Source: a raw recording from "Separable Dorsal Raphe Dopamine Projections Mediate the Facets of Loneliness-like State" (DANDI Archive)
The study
The authors image central amygdala neurons in freely moving male DAT-Cre mice with a head-mounted one-photon miniature microscope through an implanted GRIN lens. They ask how dorsal raphe dopamine input and 24 h of social isolation affect the way these neurons represent social and non-social stimuli. Dopamine neurons express red-light-gated ChrimsonR or, as a control, tdTomato.

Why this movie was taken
It is one of many sessions (group-housed with or without red light, or isolated). Here mouse C442 (dominant rank, tdTomato control) is group-housed with no red light. Neurons express GCaMP7f, brighter when active. Sessions have 5 min of arena exploration, then 10 min with a juvenile mouse and an object under cups; by protocol this excerpt, starting 7.5 min in, is from the second phase. Approach times are not given. Left: band-pass filtered, motion-corrected fluorescence; right: each pixel minus its 25th percentile in the clip, fixed contrast. An outer ring is the lens rim and may flicker with motion; dark halos come from filtering. 200 frames, 0-59.7 s, about 0.3 s apart, each averaging 6 raw frames. Scale not recorded. The clip was not chosen for its content and may be uneventful.

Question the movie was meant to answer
Which central amygdala cells, if any, change fluorescence during this period, when and where?

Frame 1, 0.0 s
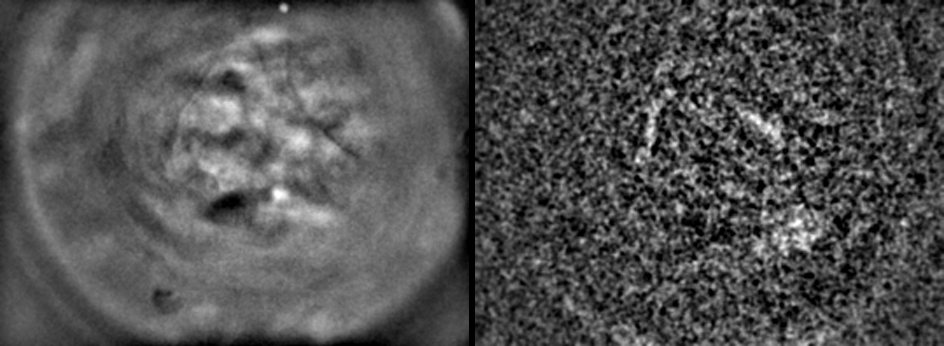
The central amygdala is a mostly GABAergic nucleus whose intermingled cell types, many inhibiting one another, turn sensory and affective input into defensive, appetitive and social responses. Spiking opens voltage-gated calcium channels, and GCaMP7f binds the incoming calcium and brightens within a fraction of a second, then dims over about a second or longer as calcium is cleared, so bursts show better than single spikes. Dorsal raphe dopamine neurons project here, but this group-housed mouse carries tdTomato and receives no red light, so any activity reflects ordinary processing, by protocol with a juvenile and an object available.

At the start, the population looks largely quiet. Labelled tissue forms an uneven, blurred mosaic in the middle of the lens, crossed by dark lines that are probably blood vessels absorbing light; one-photon imaging mixes somata with out-of-focus neuropil. Against each pixel's own low baseline, one broad, soft patch at the edge of this mosaic is modestly raised, possibly one or more deep neurons or neuropil with elevated calcium. Two narrow streaks are also raised, but their elongated shape suits vessel edges, altered by blood flow or slight tissue movement, better than cell bodies. A single frame cannot show whether the patch is rising or decaying, nor what the mouse is doing.

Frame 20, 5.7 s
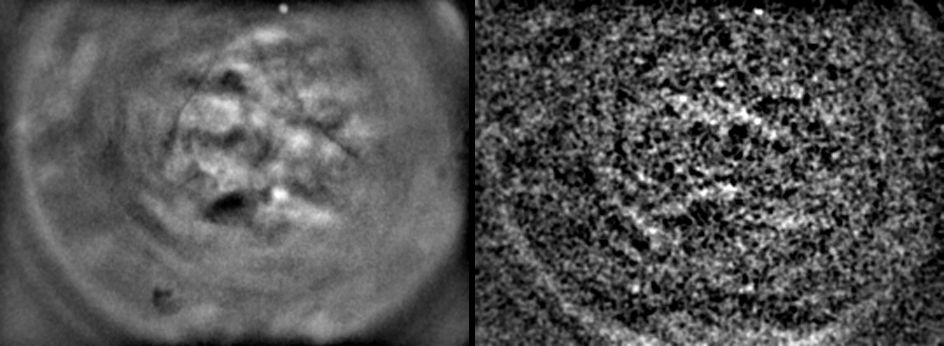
The soft patch at the edge of the labelled tissue loses most, but not all, of its raised signal. It drops by more than a third within 0.6 s, is near half its starting level by about 3 s, and stays faintly raised after that. A fast fall and a slow tail fit GCaMP7f releasing calcium after a burst in one or a few deep neurons or their neuropil, so the clip probably opened during the decay. The burst itself was not recorded, and the lens rim creeps out of register over the same seconds, so part of the slow tail may be movement.

No other cell shows a convincing rise. The curved vessel on the tissue border darkens at 2.7 and 3.0 s as the upper diagonal vessel brightens, probably because light-absorbing red cells fill one while plasma passes through the other. A short streak beside the diagonal vessel reappears at 3.9 and 5.7 s, and suits a tissue edge. At 5.7 s bright and dark edges spread across the tissue and the lens rim brightens, which points to the brain shifting slightly under the lens rather than to synchronous firing. Sparse spikes could be missed.

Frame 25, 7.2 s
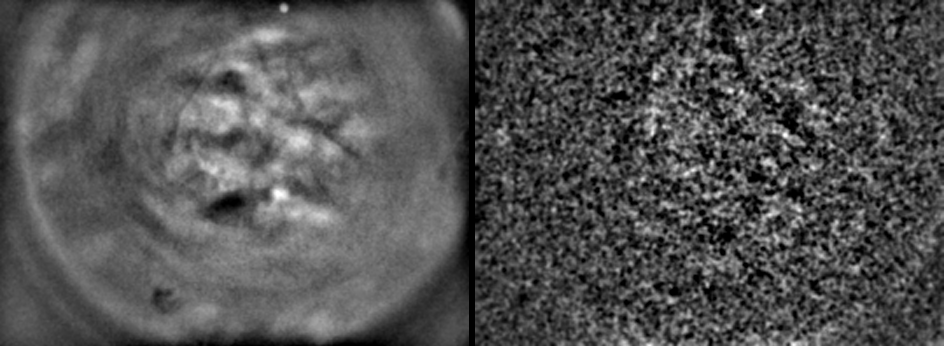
The central amygdala neurons show no convincing calcium event in this interval; the brief changes look like tissue movement and blood flow. The paired bright and dark edges and brighter lens rim persist at 6.0 s, weaken at 6.3 s and are largely gone by 6.6 s. Tissue that shifted and then settled back explains this better than many neurons firing together, because GCaMP7f would leave a fading glow in cell-sized patches.

At 6.3 s a short stretch of the diagonal vessel brightens while the curved vessel bordering the tissue darkens, and both changes are gone a frame later, too brief for a typical burst's decay. The curved vessel brightens along part of its length at 6.9 s. By 7.2 s it is near baseline and the diagonal vessel is dark along its length. Probably red-cell-rich and plasma-rich stretches pass along each vessel, changing how much light it absorbs. The earlier patch has not reactivated.

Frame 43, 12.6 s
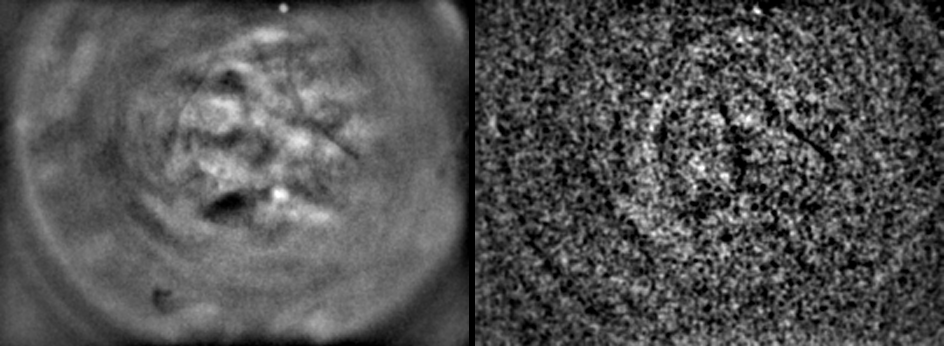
One small group of deep neurons, or their neuropil, probably fires a modest burst here, and the tissue is still enough for the reading to hold. A soft patch at the edge of the labelled tissue, just beyond the lower end of the diagonal vessel, climbs from about 9.0 s, peaks at 9.9 s, is near half by 11.1 s and reaches baseline by about 12.3 s. A rise within about a second and a slower fall fit GCaMP7f loading and then releasing calcium, and neither the lens rim nor the surrounding edges change with it. Its blurred outline suggests a source below focus. Its centre lies to one side of the opening patch, so a neighbouring source is likelier than the same one.

The curved border vessel darkens from 9.0 to 9.6 s, consistent with red cells filling it. From 12.0 s a second soft patch brightens at the lower left edge of the tissue. At 12.6 s both parts of the scene are less stable: the diagonal vessel and a second dark line deepen while faint arcs brighten around the tissue, so a small brain shift may add to this new patch. The small bright spots among these edges cannot yet be called active cells.

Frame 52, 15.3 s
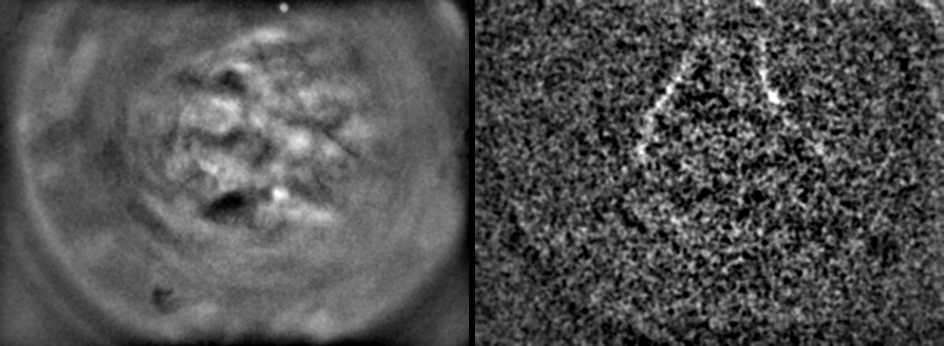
A broad group of deep neurons, or their neuropil, at the lower left edge of the labelled tissue may be active. The soft patch there, already raised by 12.6 s, peaks at 13.5 to 13.8 s, falls to about half by 14.7 s and to a third by 15.3 s. That pace suits calcium entering and then being cleared. However, the whole labelled tissue brightens slightly at the same moment, so a small focus change could account for part of the rise.

Blood flow gives the sharpest changes. The curved border vessel brightens at 13.8 s, fades, then brightens along more of its length at 15.0 and 15.3 s. The diagonal vessel lights up at 14.1 to 14.4 s with a compact swelling, which is weak at 15.0 s and bright again at 15.3 s. Probably stretches of plasma replace light-absorbing red cells and let more background fluorescence through. The swelling could be mistaken for a cell, but it switches on and off between neighbouring frames, faster than GCaMP7f normally clears, and lies along the vessel.

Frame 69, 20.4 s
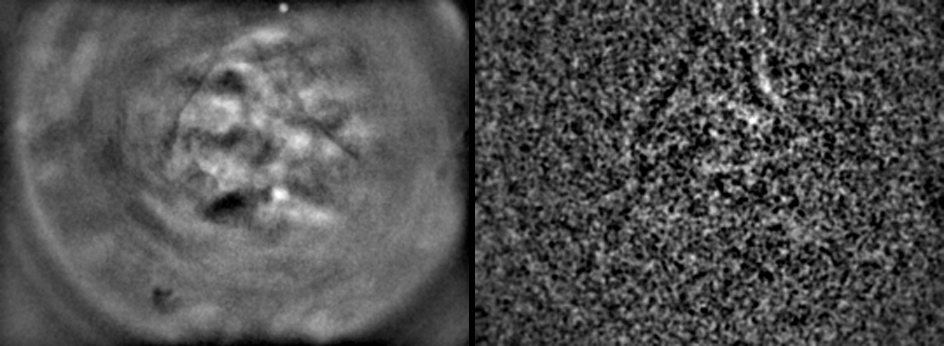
One neuron in the middle of the labelled tissue may fire at about 19 s, the best single-cell candidate so far. A compact, roughly round, cell-sized spot, away from the vessels, appears at 18.9 s, strengthens to 19.5 s at about 3% above its surroundings, and drops by 19.8 s to a faint remainder. It holds one place for three frames, and its brightness does not follow the small movements of the lens rim. A few spikes could produce it, but GCaMP7f usually fades more gently, so it is not secure. A softer patch at the lower right edge of the tissue is weakly raised from 18.6 to 20.7 s, possibly deep neurons or neuropil. The lower left patch keeps a faint tail until about 18.5 s, as slow calcium clearance would, though it is weak.

Blood vessels still give the strongest changes. The diagonal vessel lights below its swelling at 18.6 s but above it at 20.4 s, when the curved vessel darkens, fitting changing red-cell content in each. The swelling recurs in the same place, as expected of a fixed bend or branch.

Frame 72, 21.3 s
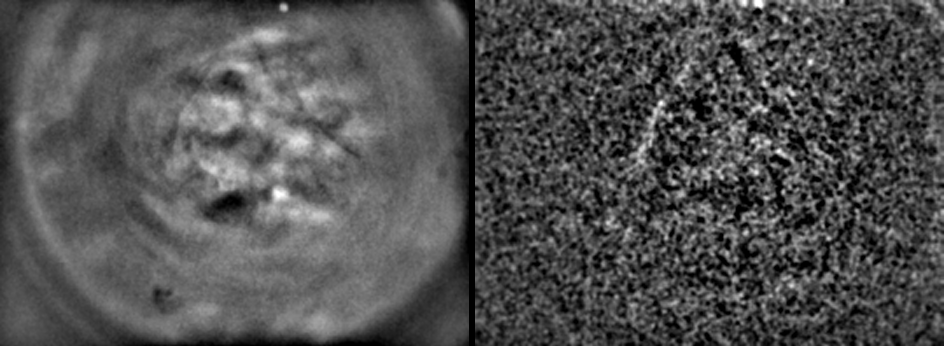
The central amygdala neurons show no convincing calcium event here; blood passing through the two vessels makes the visible change. At 20.4 s the upper diagonal vessel is bright and the curved vessel is dark. Both are near baseline at 20.7 s, and by 21.3 s the pattern has reversed: the curved vessel is bright along much of its length while the upper part of the diagonal one has darkened. The curved line itself also becomes harder to see in the tissue as it brightens.

Each streak is centred on its vessel, whereas a sideways shift would tend to leave a bright side and a dark side. Plasma replacing red cells in one vessel, and red cells refilling the other, therefore fits best. The lens edge brightens slightly at 21.3 s, so a small focus change could add to it. Small spots near the middle of the labelled tissue do not persist, and the site of the candidate neuron at 19.5 s is at most faintly raised.

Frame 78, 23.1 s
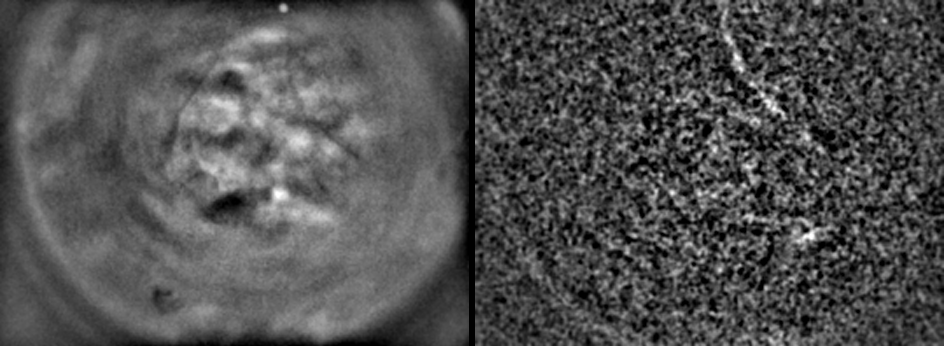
One neuron, or a small group, at the lower right edge of the labelled tissue may be starting a calcium transient. A small spot there appears at 22.5 s, is distinct at 22.8 s and brighter at 23.1 s. Growth over successive frames fits GCaMP7f binding calcium during spiking, and the spot appears at 22.8 s while both vessels are near baseline. It lies near the soft patch noted at 19.5 s, so that source may be active again. By 23.1 s, however, a thin streak and a dark fleck accompany it, so a shifted tissue edge could contribute; a slow decay would strengthen the calcium reading.

The vessels change in turn: the curved one peaks at 21.6 s, when its dark line is hard to see, and is back at baseline by 22.2 s as that line returns. The diagonal one brightens at 23.1 s. Each change follows the line of its own vessel and lasts under a second, so passing plasma and returning red cells explain it better than movement of the whole brain. The remaining neurons show no sustained rise.

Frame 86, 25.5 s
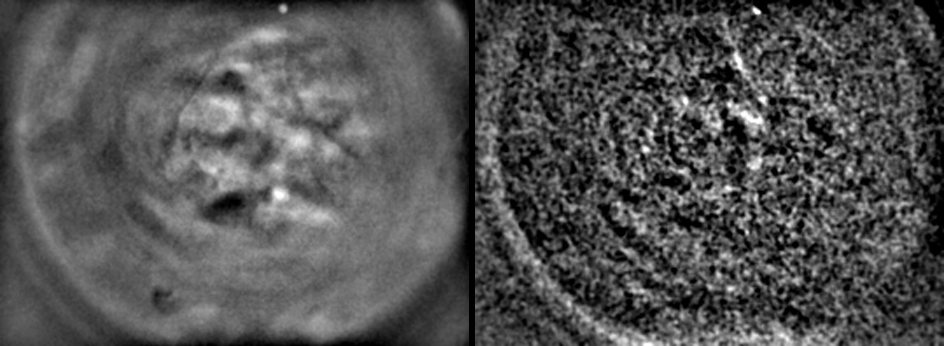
The diagonal vessel has probably filled with plasma along its upper length: it lights up at 23.4 s, the strongest change in it so far, and stays bright to 24.3 s. Fewer red cells would absorb less light and let background GCaMP7f fluorescence through. The possible transient at the lower right edge loses its compact core at 23.4 s, but a softer glow remains there at 23.4 and 23.7 s and is gone by 24.3 s. A fall over about a second is compatible with a small calcium transient, though the signal is weak.

From 24.3 s the lens rim brightens and paired bright and dark edges spread across the tissue, because the brain has shifted slightly under the lens. A compact, slightly elongated patch just below the diagonal vessel appears in that same frame and holds one place through 25.5 s. It rises and varies with the rim, so a displaced tissue edge explains it better than a neuron, despite its persistence. The curved vessel is dark at 24.6 s and faintly bright at 25.2 s while the rim stays displaced, which suggests changing blood absorption on top of the shift.

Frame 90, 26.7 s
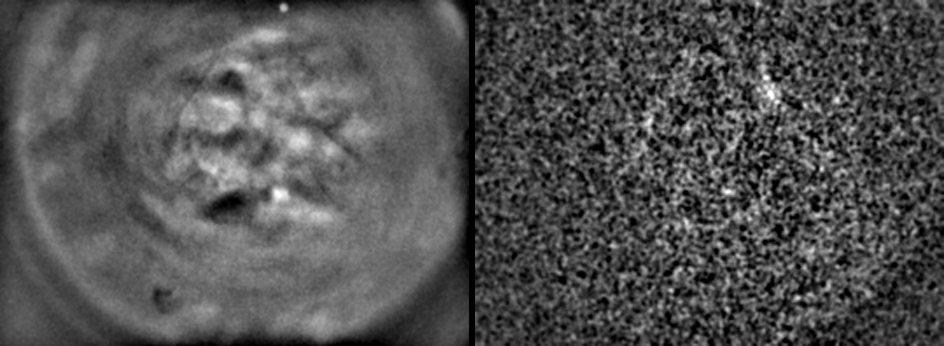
The bright patch near the middle of the labelled tissue is probably tissue displacement. It holds from 25.5 to 26.1 s, with a neighbouring spot flaring beside it at 25.8 s. It is then lost by 26.4 s, in the same step that the lens rim and the paired bright and dark edges return toward baseline. GCaMP7f in an active neuron should have dimmed gradually after the brain settled; about two seconds of persistence reflected how long the tissue stayed shifted.

At 26.7 s a compact, soft-edged spot appears on the diagonal vessel, just above its recurring swelling. It is not distinct at 26.4 s and the rim stays quiet, so the brain has not moved far. Its place on the vessel makes changing blood absorption likelier than a neuron loading calcium, but a single frame cannot decide; gradual decay would favour a neuron. The other neurons stay near baseline.

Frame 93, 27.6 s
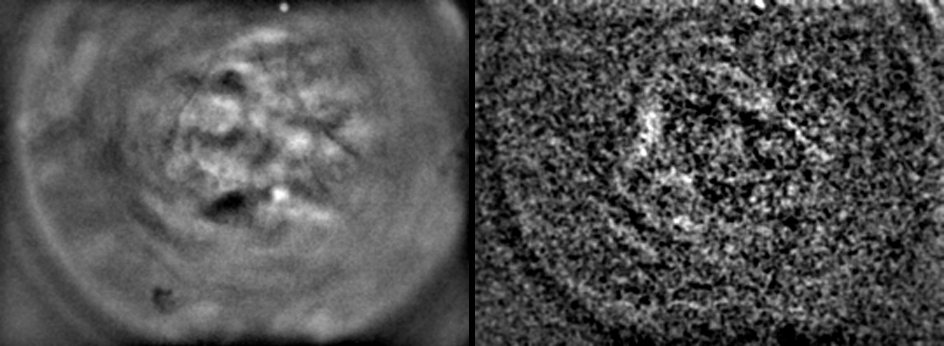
No central amygdala neuron shows a secure calcium transient here; the brain is being displaced again, this time the opposite way. From 27.0 to 27.6 s bright and dark arcs build around and beyond the labelled tissue. The lower left stretch of the lens rim, bright during the previous shift, now turns dark, while the opposite edge brightens. The arcs include areas without evident labelled cells, so synchronous firing is a poor explanation. A head movement that swings the brain slightly under the lens is likely, though behaviour is not shown.

The spot on the diagonal vessel at 26.7 s does not decay as a single compact source. It weakens and breaks up by 27.0 s, a softer patch lies nearby at 27.3 s, and by 27.6 s the signal forms a broken diagonal band, as blood absorption and displacement along the vessel would give. The left border of the tissue brightens from 27.3 s, and small patches appear at its lower left edge by 27.6 s. Their appearance alongside the arcs favours displacement over local firing.

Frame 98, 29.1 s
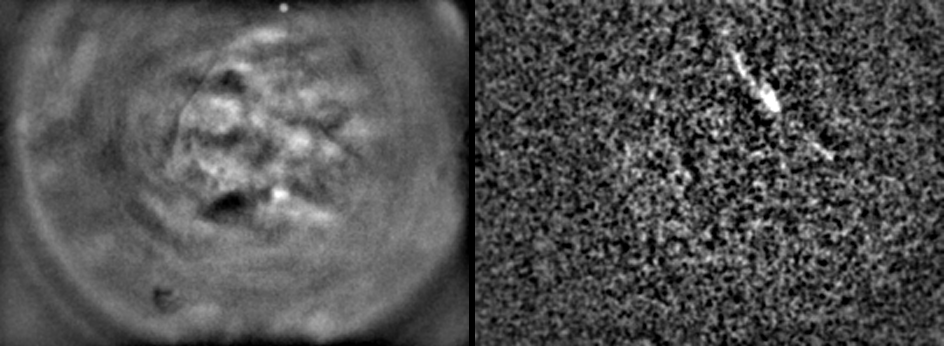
Blood passing through two small vessels explains the strongest changes better than neuronal firing. As the brain settles, the broad arcs and the small patches at the lower left tissue edge are largely lost by 28.2 s, and the lens rim is quiet by 28.8 s, so those patches were probably displacement. The curved vessel nevertheless stays bright and lights along more of its length through 28.5 and 28.8 s. By 29.1 s it is back at baseline with its thin dark line clear again, while the upper diagonal vessel, its swelling and a stretch below it brighten within one frame.

Neither streak has an obvious dark partner, and the surrounding tissue is still. Probably red-cell-poor plasma fills a stretch of vessel, absorbing less light until red cells return, although a small local focus change remains possible. No neuron shows a convincing calcium transient.

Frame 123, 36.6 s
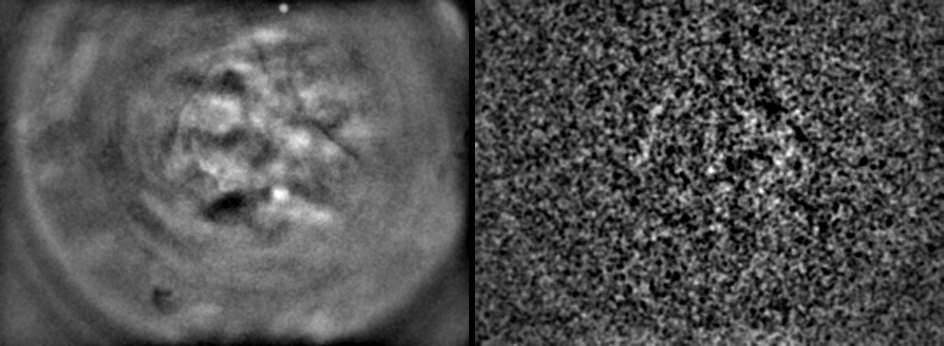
The two small vessels keep changing how much light they absorb, while no central amygdala neuron shows a secure calcium transient. The diagonal vessel's bright stretch is gone by 30.3 s, when the curved vessel is lit, as it is again at 33.0 s. By 34.2 s the curved vessel is dark, and at 35.4 s it is dark along most of its length while the upper diagonal one brightens. At 36.6 s the diagonal vessel is dark and its line stands out in the tissue. Narrow changes both above and below baseline, confined to the vessels, fit alternating red-cell-rich and plasma-rich stretches, though small focus shifts could contribute.

Two compact spots in the middle of the labelled tissue at 31.5 s could be neurons, but the lens rim brightens with them and they are lost by 33.0 s, so displacement is at least as likely. A faint patch beside the dark diagonal vessel at 36.6 s is equally unproven. Brief transients between these widely spaced views could be missed.

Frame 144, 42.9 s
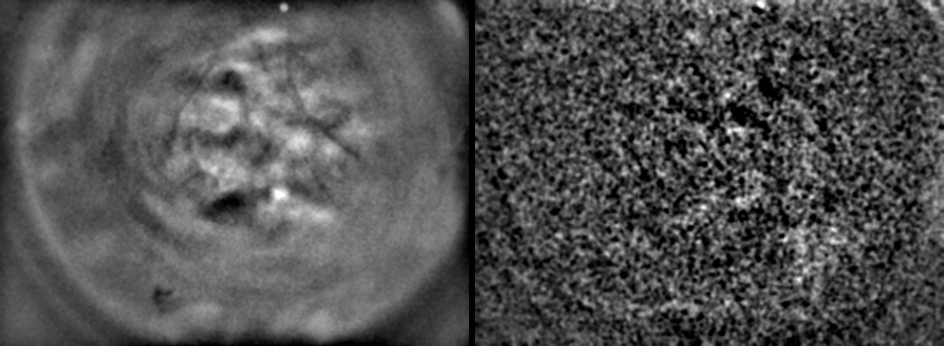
One small neuron in the lower middle of the tissue may be active near 41 s. A compact spot on a structure that is bright throughout starts to rise by 39.9 s, is clearest at 40.8 and 41.1 s, and fades over about a second, reaching near baseline by 43 s. Rise and gradual fall in one place suit GCaMP7f, and the spot does not follow the lens rim's small movements. The change is only a few per cent, so it remains a candidate. The faint patch beside the diagonal vessel at 36.6 s does not persist.

A broad soft patch of deep neurons or neuropil also appears at the lower right edge of the tissue at 42.6 s and is clearer at 42.9 s, centred further out than the opening patch. The upper corner of the lens rim brightens with it, so slow decay is needed to support activity.

Blood flow is vivid. The diagonal vessel lights along its whole length at 40.2 s. At 41.7 s it and the curved vessel are both bright, while a narrow dark stretch marks another thin vessel; by 42.0 s that dark stretch lies further along, as a passing column of red cells would. By 42.9 s the curved streak is gone and the upper diagonal vessel looks dark.

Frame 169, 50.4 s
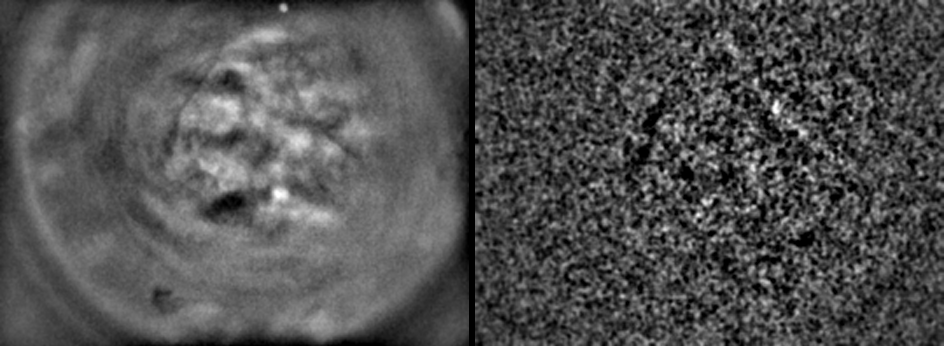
The deep source at the lower right edge of the labelled tissue gains a little support as active neurons or neuropil. The patch that rose by 42.9 s holds through 43.5 s and is still visible at 44.1 s, when the rim is quieter, then fades by about 45 s. A fall over one to two seconds suits GCaMP7f releasing calcium. The rise is small, however, no larger than several other fluctuations at that edge, and the return at 46.5 to 46.8 s is briefer and weaker still. After 48 s the edge sits below its usual level, but so does the labelled tissue as a whole, which suggests a slight focus or brightness change rather than local inhibition. The soft outline means I cannot assign the signal to one cell.

The clearest event is vascular. At 43.8 s the diagonal vessel lights along its whole length, including the swelling, while the curved vessel turns dark; both reverse within a frame, as plasma and red cells swapping places would. The upper diagonal vessel is dark by 44.7 s. At 50.4 s the diagonal vessel brightens in part while the curved one darkens again. Elsewhere the neurons stay near baseline.

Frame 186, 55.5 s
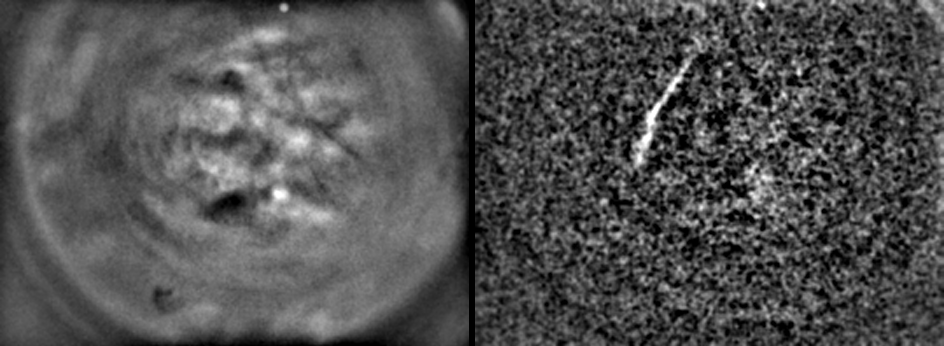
The curved vessel has probably lost most of its light-absorbing red cells along its visible length, while no central amygdala neuron fires securely. It is near baseline in the quiet view at 54.6 s, then at 55.5 s it brightens more continuously than before as its dark line nearly disappears from the tissue. Passage of plasma, or a brief stall upstream, would let more background GCaMP7f light through. A small focus change could contribute, since part of the lens edge also brightens. The diagonal vessel, dark in its upper part at 51.3 s, is bright above and dark below at 52.8 s, consistent with alternating red cells and plasma.

One neuron near the lower end of the diagonal vessel may fire at 52.2 s: a compact spot appears there and is only faint at 52.8 s. The lens rim changes around the same time, so displacement remains plausible. A soft patch in the middle of the tissue at 55.5 s could be deep neurons, but needs later decay to support it.

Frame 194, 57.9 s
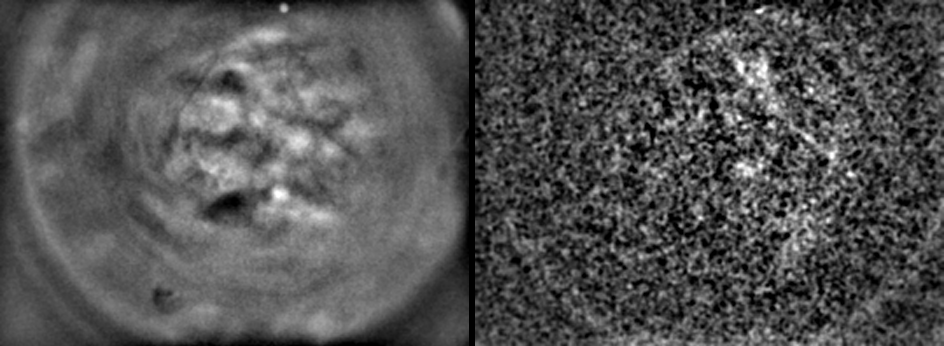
A group of deep neurons, or their neuropil, in the middle of the labelled tissue may be active. The soft patch seen at 55.5 s stays almost as strong through 56.1 s, falls to about half at 56.4 s, and remains partly raised to 57.6 s. Its brightness does not follow the lens rim, and a plateau with partial decay suits calcium better than a tissue edge, although edges and rim do shift around 56 s.

At 57.9 s a compact spot appears just above it, at the place of the candidate neuron of about 19 s. Recurrence at one site, apart from the vessels, strengthens that candidate, but the spot stands out in one frame only. The lower right edge also brightens again from 57.3 s and is well raised, though diffuse, by 57.9 s. The rim brightens only slightly with it, so slow decay is needed to separate calcium from movement.

The curved vessel loses about half its brightness by 55.8 s, stays partly bright to 56.1 s, and its dark line returns by 57.0 s, so any plasma gap lasted about a second rather than being a lasting stall. At 57.9 s the lower diagonal vessel brightens as its dark line fades, fitting changed absorption or focus better than firing.

